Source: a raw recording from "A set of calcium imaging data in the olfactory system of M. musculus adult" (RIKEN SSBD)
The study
In vivo two-photon GCaMP imaging of the adult mouse olfactory system (sensory neurons, their axon terminals in glomeruli, and mitral/tufted cells), comparing activity during nasal airflow and during odors at several dilutions.

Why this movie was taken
It is one recording of many, not chosen for what it shows, and may be uneventful. A living, tracheotomized mouse expresses the calcium sensor GCaMP3 in mitral/tufted cells (dendrites in glomeruli, inferred). Odor: anisol 1:100 (from the file name). Artificial sniffing, one cycle per 0.6 s (inferred). Stimulus times are not recorded; onset at about 55 s is inferred from other timing in the series, and the end is unknown. Both panels show the same 509 x 509 µm field. Left: fluorescence (gray). Right: dF/F against the mean of 48-53 s: black no change, red +30%, yellow +80%, white +150% or more, blue -25%, cyan -50%. 88 frames, 0.429 s apart, 39.9 to 77.3 s of an 81 s recording; 3-frame running mean, blurred, no motion or bleaching correction. Single sniffs are not resolved; fast flicker or banding may be aliasing.

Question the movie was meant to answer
Does mitral/tufted cell calcium signal change around the time of anisol delivery, and if so where, when and in which direction?

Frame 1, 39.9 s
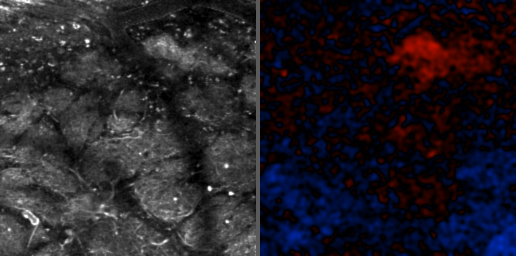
This is the glomerular layer of the olfactory bulb, where sensory axons carrying the same odorant receptor converge on one glomerulus and excite the apical dendritic tufts of its mitral and tufted cells. Periglomerular and short-axon cells shape that drive, largely by inhibition, so an odor can raise calcium in some glomeruli and lower it in others. GCaMP3 in the mitral/tufted dendrites reports calcium entering with spikes and synaptic input. The tufts fill rounded neuropil territories, roughly 100 µm across, with brighter dendrite-like processes curving along some borders; the dark bands between them are probably blood vessels. Because the mouse is tracheotomized, artificial sniffing sets the nasal airflow, which itself can drive sensory neurons mechanically. The experiment asks how anisol changes this airflow-driven state.

The odor is presumably still about 15 s away, yet the glomeruli are not uniform. One bright glomerular territory near the large vessel averages about 17% above its 48-53 s level, up to 25% locally, and its neighbouring neuropil about 10%, while several glomeruli at the opposite side of the field sit about 5-12% below theirs. Calcium therefore differs regionally before odor, probably from spontaneous or airflow-driven activity, though slow drift or aliased sniffing could contribute; this first frame averages fewer exposures, so single sniffs are less smoothed out. Because the reference comes later, "below" does not mean inhibited.

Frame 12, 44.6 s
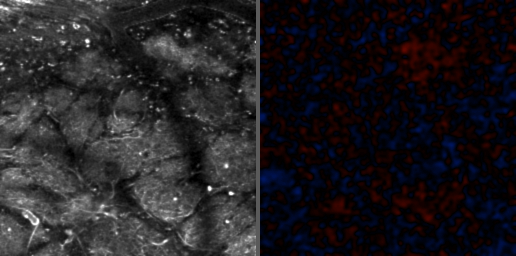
The mitral/tufted tufts keep fluctuating around their resting calcium level, glomerulus by glomerulus, with no sustained shift before the presumed odor. The bright territory near the large vessel loses its elevation within a second, regains some by about 41.6 s and more at 42.9 s, then falls back to a faint excess now. The glomeruli that began below reference are near it by 40.8 s, and the cluster at the far corner briefly goes above it. Around 42.5-42.9 s, one large glomerulus dips slightly while its neighbour across the dark band rises, so the whole field is not brightening or dimming together.

These quick reversals make bleaching or slow drift, which I allowed earlier, a poor explanation for the initial pattern. Airflow-driven input differing between glomeruli, plus local inhibition, is plausible. However, a 0.6 s sniff sampled every 0.429 s would alias to roughly 1.5 s, close to the spacing of these rises, so their apparent rhythm is not necessarily the cells' own. This is the variability an odor response must exceed.

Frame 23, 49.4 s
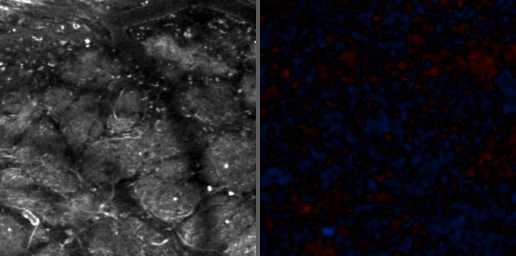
The mitral/tufted tufts stay in the airflow-driven, pre-odor state, with calcium fluctuations of a few percent that reverse within about a second and leave no lasting shift. The large glomerulus beside the dark band is within about 1% of reference at 44.6 s, about 3% below it at 46.3 s, and about 4% above it in its lower part alone at 47.6 s. The glomerulus directly across the band stays near reference at 46.8 and 47.6 s; it is the far-corner group that is faintly raised at 46.8 s and about 3% below at 47.6 s. Neighbours can therefore differ, but such small swings do not establish that this pair opposes each other.

Tufts in other work fire at different phases of the sniff, and local inhibition can add to such differences. The tissue does not shift measurably, so movement is an unlikely source. The bright territory near the large vessel peaks at 44.2, 45.9 and 47.6 s, on average 1.5-1.7 s apart, close to the 1.5 s expected from aliased sniffing. These rises are therefore probably its sniff-by-sniff activity seen at a false, slower rhythm. The weaker contrast from 48.5 s does not show that the cells have quietened, because these frames fall inside the reference window.

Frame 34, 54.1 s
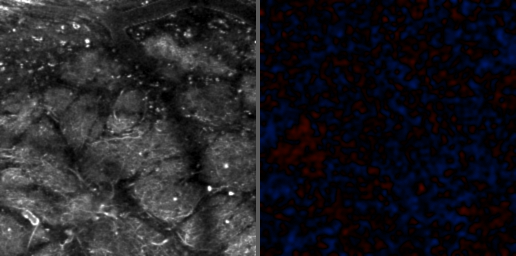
Mitral/tufted tufts are still in the airflow-driven state, but one large glomerulus beside the dark band now gives a clear brief signal. At 50.2 s calcium rises weakly across nearly its whole territory, stopping near its borders, and is gone by 51.1 s. Slight tissue movement, which I allowed earlier, would more likely brighten one edge and dim the other, so a real calcium rise fits better here. Sister tufts share receptor input and, in other work, are coupled by gap junctions and glutamate spillover, which could explain why they rise together.

Other territories take turns: a lateral group and glomeruli across the band at 51.1 s, then the central neuropil at 52.4 s. The lateral group is up again at 54.1 s while much of the field is at or slightly below reference. Because it rose similarly at 51.1 s, and odor is inferred only at about 55 s, this is probably more baseline fluctuation, not an anisol response.

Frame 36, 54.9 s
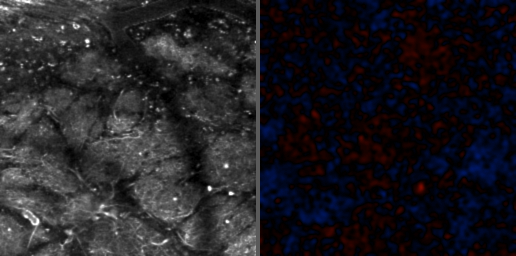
The mitral/tufted tufts show a mixed pattern at the presumed threshold of odor delivery, with calcium rising weakly in some territories and falling in others. The lateral group's rise fades between 54.1 and 54.9 s while the central neuropil begins to rise at 54.5 s. By 54.9 s the bright territory near the large vessel is up too, and the large glomerulus across the dark band has dipped about 5% across much of its area. These changes are no larger than the earlier airflow-period fluctuations and involve the same territories, so they do not yet show an anisol response. Lateral inhibition could produce such opposed changes, but so could differing sniff phases.

Inside the large glomerulus beside the band, a spot about 15-20 µm across brightens from 54.1 s to nearly 20% above reference while the tuft around it does not. The same spot had brightened by about 15% at 42.5-43.8 s, so it is probably one cell or thick dendrite with occasional spontaneous events rather than an early sign of odor. Each episode lasts little longer than the three-frame average, so each may be a single brief event.

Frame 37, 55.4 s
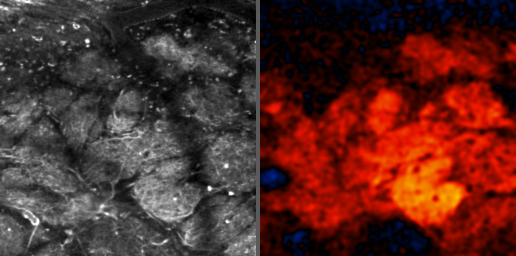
The mitral/tufted tufts now respond abruptly and together, most probably to anisol reaching the receptor neurons. Within one frame, about 0.4 s, calcium rises across most glomeruli, far beyond the earlier fluctuations: roughly 20-40% in many, and about 50% in the large glomerulus beside the dark band, which brightens in the raw fluorescence too. Because each frame averages three exposures, a response present in only one of them is diluted threefold, so the true jump could be near 150% and may begin slightly after this time stamp.

The strongest rise fills this tuft and drops sharply at its lower border, as expected if anisol binds its receptor particularly well. A 1:100 dilution could recruit many other receptors, explaining the breadth, though a pressure change from odor switching could contribute. The neighbour across the band reverses its dip and rises by about 20%. Neuropil at the lower centre and the small glomerulus beyond the ringed one stay near reference, and a lateral patch is about 10% below it, perhaps through weak or late input or inhibition.

The small spot seen at 54.5-54.9 s no longer stands out, so nothing suggests it seeded this response. A very bright cell-like body nearby rises less than its tuft, perhaps because its sensor is near saturation.

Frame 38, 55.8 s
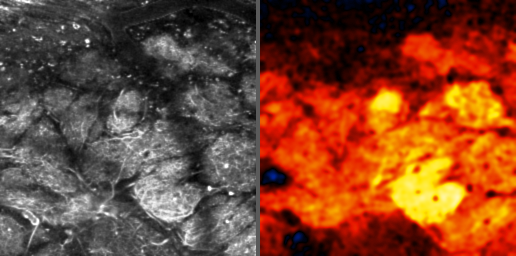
The anisol-associated response is still building, and the mitral/tufted tufts now separate more clearly by glomerulus. The large glomerulus beside the dark band reaches about 90% above reference, while most surrounding neuropil is at 35-60%. Its two successive rises are similar, about 49 and 40 percentage points, just as three-frame averaging would spread one abrupt jump, so this tuft probably switched on within a single frame. Other tufts really do follow later: the small glomerulus ringed by bright processes accelerates, from about 36% to 87% in its upper part, and the small one beyond it goes from about 2% to 35%. The ringed glomerulus's lower part lags at about 60% across a sharp boundary, so this may be two glomeruli with different receptors. Receptor affinity, odor arrival and local inhibition could all set these different time courses.

A thin process beside the large glomerulus also brightens, probably a dendrite carrying the signal. The lateral patch stays about 10-15% below reference while its surroundings rise, which suggests local inhibition or reduced input there, its cause unproven. The lower-centre neuropil has reached only about 13% above reference, so it is probably a late responder rather than an inhibited one.

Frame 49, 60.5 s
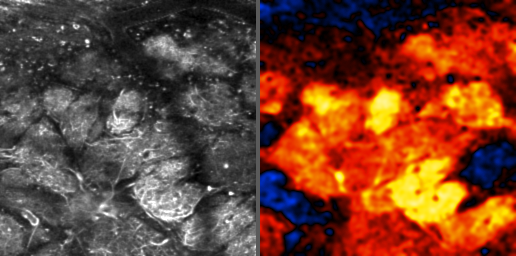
The mitral/tufted tufts pass from broad recruitment to a sustained, sharply sorted response. Calcium peaks between 56.2 and 57.1 s, at about 125% above reference in the large glomerulus beside the dark band and about 145% or more in the ringed one's upper part, then sags to about 80% and 100%. A broad glomerulus between the large vessel's territories and the one across the band reaches about 113% but halves by now. Receptor adaptation and growing inhibition could both cause these declines. The small glomerulus on the far side of the ringed one peaks later, at about 57.5 s, near 143%, so the large tuft responded early but is not the most strongly raised.

The large neighbour across the band does the opposite: its rise of nearly 60% collapses to near reference by 57.5 s, then settles about 5-10% below it from 58.8 s, dimming in raw fluorescence too. The lateral suppressed area expands over neuropil that had also been excited. Brief drive overtaken by periglomerular or short-axon inhibition would fit. In other work, however, suppressed mitral/tufted calcium nearly always came with reduced glutamate input to the same glomerulus [PMC8059884], so a loss of the airflow-driven sensory input is at least as likely. The glomerulus-shaped border makes movement or bleaching unlikely.

The ringed glomerulus's lower part follows its upper part by about half a second and stays a fifth lower, so the two-glomeruli reading remains open.

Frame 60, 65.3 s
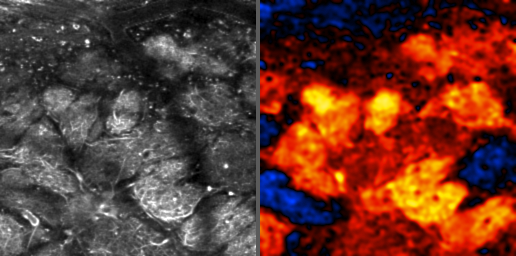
The mitral/tufted tufts hold the same anisol map, but excitation now wanes at different rates in different glomeruli. The large glomerulus beside the dark band sags from about 80% to 57% above reference. The ringed one's upper part wavers and falls from about 100% to 75%, while the small glomerulus beyond it, on the side of the lateral suppressed patch, stays near 80%. Weakly driven central neuropil loses proportionally more, from about 33% to 18%, and a rounded territory within it fades from 27% to 13% by 62.3 s, partly recovers, then returns to about 13%.

This uneven decline argues against uniform bleaching. Receptor adaptation could contribute, with local inhibition suppressing weak inputs most and so sharpening contrast between glomeruli. The glomerulus across the band stays about 10% below reference and the lateral area about 10-20%, so their suppression outlasts the initial burst and does not weaken as excitation does; persistent inhibition or reduced sensory release would fit. Nothing resembles an abrupt odor offset. The ringed glomerulus and the territories near the large vessel ripple about every 1.5 s, with rises at 61.4 and 64.4 s, as aliased sniffing predicts, so airflow probably keeps pacing these tufts during odor.

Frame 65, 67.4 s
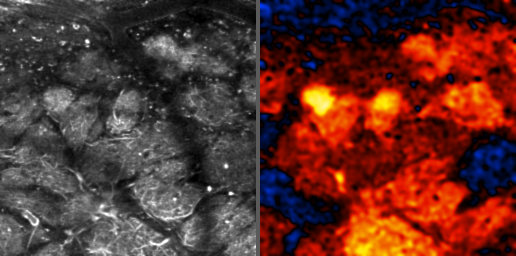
The anisol map abruptly reorganizes at 67.4 s, probably because odor delivery ends, about 12 s after the response began. Until 67.0 s the mitral/tufted tufts hold the earlier pattern. Within the next 0.4 s calcium in the large glomerulus beside the dark band falls from about 50% to 28% above reference, and the lateral excited territory beside the suppressed patch roughly halves. A loss this fast and shared fits withdrawn receptor drive better than adaptation.

The lower-centre neuropil does the opposite, jumping from about 20% to 55% and brightening in raw fluorescence, while the small glomerulus beyond the ringed one rises from about 73% to nearly 100%. This looks like an off-response: inhibition that had capped these tufts may lift before their excitation fades. In other work, off-responses are uncommon, seen occasionally in mitral cells but not in external tufted cells [PMC4219419], and in about 2% of responding glomerular regions [PMC3578271]. A valve-related airflow pulse could also excite them. The lateral suppressed patch starts to recover, but the glomerulus across the band stays about 8% below reference, so suppression does not end uniformly.

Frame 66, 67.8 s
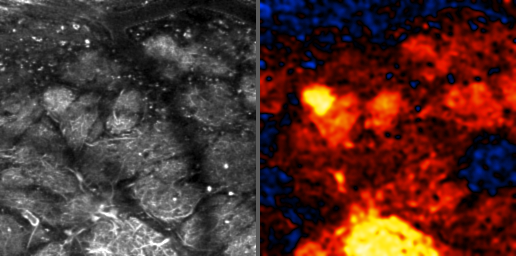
The mitral/tufted tufts diverge further after the presumed odor end: most lose calcium while the lower-centre glomerulus keeps gaining it. Its tuft climbs from about 55% to 95% above reference, and its fine branching dendrites brighten in raw fluorescence. The rise stops sharply at the border with the large glomerulus beside the dark band, which falls again, to roughly 20%. The ringed glomerulus's upper part drops from about 65% to 45%, a decline that could partly reflect GCaMP3's slow decay and frame averaging.

Such opposed neighbours favour an off-response, perhaps rebound or release from inhibition driven by the formerly active glomeruli. A valve-related pressure pulse should excite more broadly, so it is less likely, unless this glomerulus's receptors are unusually airflow-sensitive. The small glomerulus beyond the ringed one stays near 100%, so excitation does not end everywhere at once. The glomerulus across the band remains about 7% below reference while the lateral area reaches reference, so the two suppressed regions recover differently.

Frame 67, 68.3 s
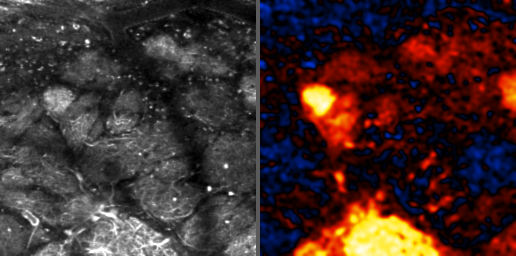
Most mitral/tufted tufts have now lost their anisol drive, while a few glomeruli stay strongly active. Calcium in the large glomerulus beside the dark band reaches roughly reference, and the ringed one falls to about 10-15%. The decline takes about a second, but three-frame averaging alone spreads a sudden loss over that long, so GCaMP3's own decay cannot be separated from it. Streaks remain in the large tuft, perhaps slower-clearing dendrites, although paired rises and dips there could reflect slight tissue movement.

The lower-centre glomerulus reaches about 107%, the small one beyond the ringed one brightens to nearly 120%, and an edge territory on the far side rises to about 55%. Persistence in separate glomeruli weakens a brief valve pulse; rebound, released inhibition or lingering odor at sensitive receptors remain possible.

The lateral suppressed area is back near reference over most of its extent, continuing the recovery that began at 67.4 s, while the lateral territory beside it that anisol had excited slips about 4% below. Suppression and undershoot are thus trading places there. The glomerulus across the band stays about 7% below, suggesting that inhibition or reduced sensory release outlasts excitation.

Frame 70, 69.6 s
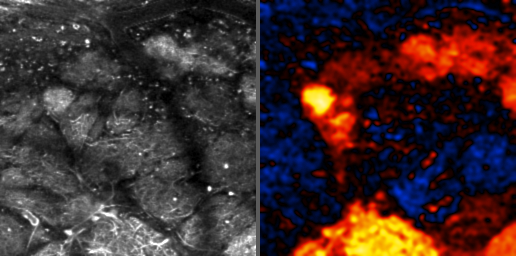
The mitral/tufted network is moving into a post-odor state in which some formerly driven tufts undershoot while others become active late. Calcium in the large glomerulus beside the dark band passes through reference and averages about 6% below it, reaching 15% below in parts of its tuft, and the ringed glomerulus returns to about baseline. GCaMP3 decay alone would stop at baseline, so adapted receptor neurons, lingering inhibition or an after-hyperpolarization may be reducing the airflow-driven activity.

The bright territory near the large vessel and its neighbour do the reverse. Having fallen to about 20% as odor ended, they climb to 35-40% and brighten in raw fluorescence, and the far-corner cluster rises from about 13% to 35%. This area also fluctuated before odor, but the larger, sustained rise is harder to attribute to aliased sniffing. Delayed release from inhibition is plausible, as is restored airflow drive.

The lower-centre glomerulus and the small one beyond the ringed one stay strongly active but sag to about 72% and 102%. The glomerulus across the band remains about 9% below reference, and the lateral dip of 3-6% now includes neuropil that anisol had excited.

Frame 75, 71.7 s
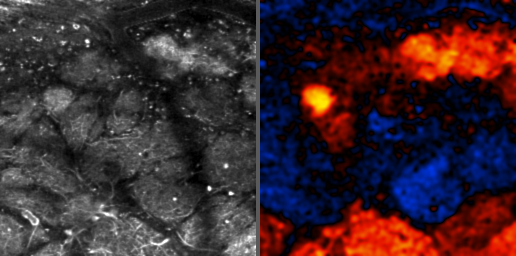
A glomerulus that anisol drove early and strongly now has the deepest undershoot in the field. In the large glomerulus beside the dark band, mitral/tufted calcium slides to about 14% below reference and the deficit fills its whole tuft to the borders. Its raised streaks fade in place over about two seconds, favouring slowly clearing dendrites over movement. The ringed glomerulus splits: its lower part dips about 11%, but its upper part, which anisol raised at least as much as the large one, sits about 7% above reference. Strong drive alone therefore does not predict an undershoot. Adapted receptor neurons, presynaptic inhibition of their terminals or after-hyperpolarization could each weaken airflow-driven input in a glomerulus-specific way. The glomerulus across the band, low since early in the odor, stays down, so its cause may differ.

The off-responding lower-centre glomerulus declines from about 72% to 34%, and the small one beyond the ringed one more slowly, from about 102% to 73%. Transient rebound or clearing of residual odor would fit. The territories near the large vessel reach nearly 50% at 70.0 s, dip, and return by 71.7 s; that ripple matches aliased sniffing, riding on a lasting elevation, so late activity is not one shared wave.

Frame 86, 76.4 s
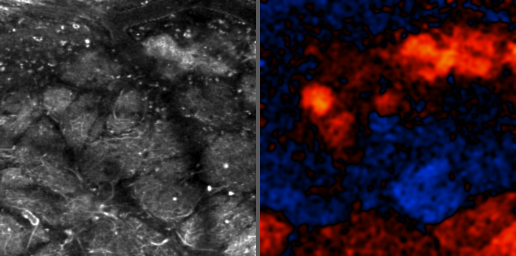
The post-odor network is relaxing unevenly: late excitation is fading while the undershoot in the large glomerulus beside the dark band hardly recovers. Mitral/tufted calcium in the lower-centre glomerulus declines from about 34% to 10% above reference, and in the small one beyond the ringed one from about 73% to 44%, consistent with a transient rebound or clearing of residual odor. The territories near the large vessel lose only a little, from the mid-40s to just under 40% beneath their 1.5 s ripple, so their activity probably has another source, such as restored airflow drive.

The large glomerulus stays about 12% below reference, some 9 s after the presumed odor end. Such persistence makes a brief after-hyperpolarization less likely than adapted receptor neurons or lasting presynaptic inhibition. In other work, a 30 s odor exposure weakened later glomerular responses for minutes, mainly by peripheral adaptation [PMC4585128]. The suppressed glomerulus across the band ends slightly closer to reference, at about 6% below.

The ringed glomerulus's upper part holds about 15% above reference from 73.4 s while its lower part stays about 10% below, strengthening my two-glomeruli reading. A neighbour of the small glomerulus peaks near 73.4-73.8 s at about 34%, then fades.

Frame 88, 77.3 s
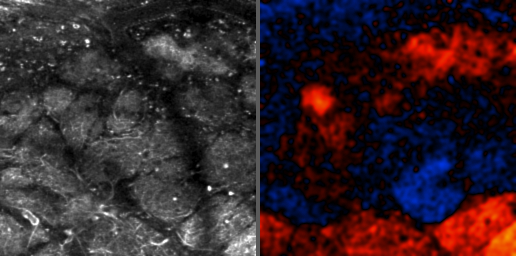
The mitral/tufted tufts fluctuate in opposite directions as the movie closes. Within about a second, calcium in the lower-centre neuropil rises from about 9% to 17% above reference and in the far-corner glomeruli from about 25% to 43%, while the territories near the large vessel fall from about 37% to 24%. These regions also differed from one another before odor, and this last frame averages fewer exposures, so it lets more of the individual sniffs through; aliased sniffing is likelier than a new off-response. The small glomerulus beyond the ringed one still wanes, to about 35%. The ringed one's upper part eases to about 11% while its lower part remains about 6% below reference, so its split narrows but persists.

The large glomerulus beside the dark band remains about 11% below reference to its borders, about 10 s after the presumed odor end. One of anisol's earliest and strongest targets thus ends depressed, probably through adapted receptor neurons or lasting inhibition, which calcium in these cells alone cannot distinguish.

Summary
In each olfactory bulb glomerulus, receptor-neuron axons excite mitral/tufted tufts while periglomerular and short-axon cells restrain them; GCaMP3 reports the resulting calcium. From 39.9 to 54.9 s, under artificial sniffing, tufts showed mostly weak, reversing fluctuations that differed between glomeruli; near the large vessel they repeated every 1.5 s, the rhythm expected from aliased 0.6 s sniffs. At 55.4 s calcium rose across most glomeruli, probably as anisol arrived. The large glomerulus beside the dark band probably jumped within a single frame and peaked at about 125% above reference; the ringed one's upper part and the small one beyond it peaked slightly later, near 145%. The response then became sorted: strong tufts stayed high and slowly sagged, while the glomerulus across the band fell about 10% below reference and a lateral area 10-20%. At 67.4 s, the probable odor end, most driven tufts began losing calcium, nearing baseline within about a second. The lower-centre glomerulus instead rose to about 107%, and the small one beyond the ringed one to nearly 120%; both then faded. The large glomerulus undershot from 69.6 s, reached 14% below reference and was still 11% low at 77.3 s.

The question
Yes, mitral/tufted calcium changes around the presumed anisol delivery, in both directions. The 54.9 s frame shows only weak fluctuations; 55.4 s shows the abrupt, widespread rise. The 65.3 s frame shows sustained excitation, strongest in the small glomerulus, the ringed one and the large one, alongside suppression across the band and laterally. The 68.3 s frame shows late excitation at the lower centre, and 77.3 s the large glomerulus's undershoot. Two other anisol recordings of this field repeat the onset, the suppression, the late lower-centre rise and the undershoot at nearly the same times, so these are reproducible rather than chance fluctuations. The territories near the large vessel vary more, peaking at about 85% here but 43-51% there. The movie answers where, when and in which direction clearly, but attribution to anisol only partly: stimulus times are inferred, there is no blank-air control, and single sniffs are unresolved.

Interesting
1. The lower-centre glomerulus was driven moderately and late, peaking near 57% and fading to about 20%, but rose to about 107% after 67.4 s, and to 98-109% in the other two recordings. This could be an off-response through released inhibition or rebound; lingering odor or a repeated valve pulse are alternatives. The rise is certain, its cause is not. Off-responses have been seen in mitral but not external tufted cells [PMC4219419]. Blank-valve trials, recorded odor concentration and imaging of its sensory terminals would help separate these.

2. The glomerulus across the band rose nearly 60%, then fell below reference from 57.5-58.8 s, outlasting the odor. Brief drive overtaken by inhibition is possible, but suppressed mitral/tufted calcium elsewhere nearly always came with reduced glutamate input [PMC8059884], so lost sensory drive is at least as likely. Imaging glutamate and mitral/tufted calcium together, with local GABA-receptor block, would test it.

3. The large glomerulus, an early and strong responder, ended with the deepest undershoot, here and with smaller size (9-10%) in the other recordings. Yet the ringed one's upper part, raised at least as much, ended above reference, so drive strength alone does not explain it. Adapted receptor neurons or presynaptic inhibition could have weakened its airflow drive. The undershoot is well supported; its cause is uncertain. Varying dilution and duration, stopping airflow afterwards and blocking presynaptic GABA-B receptors would test it.

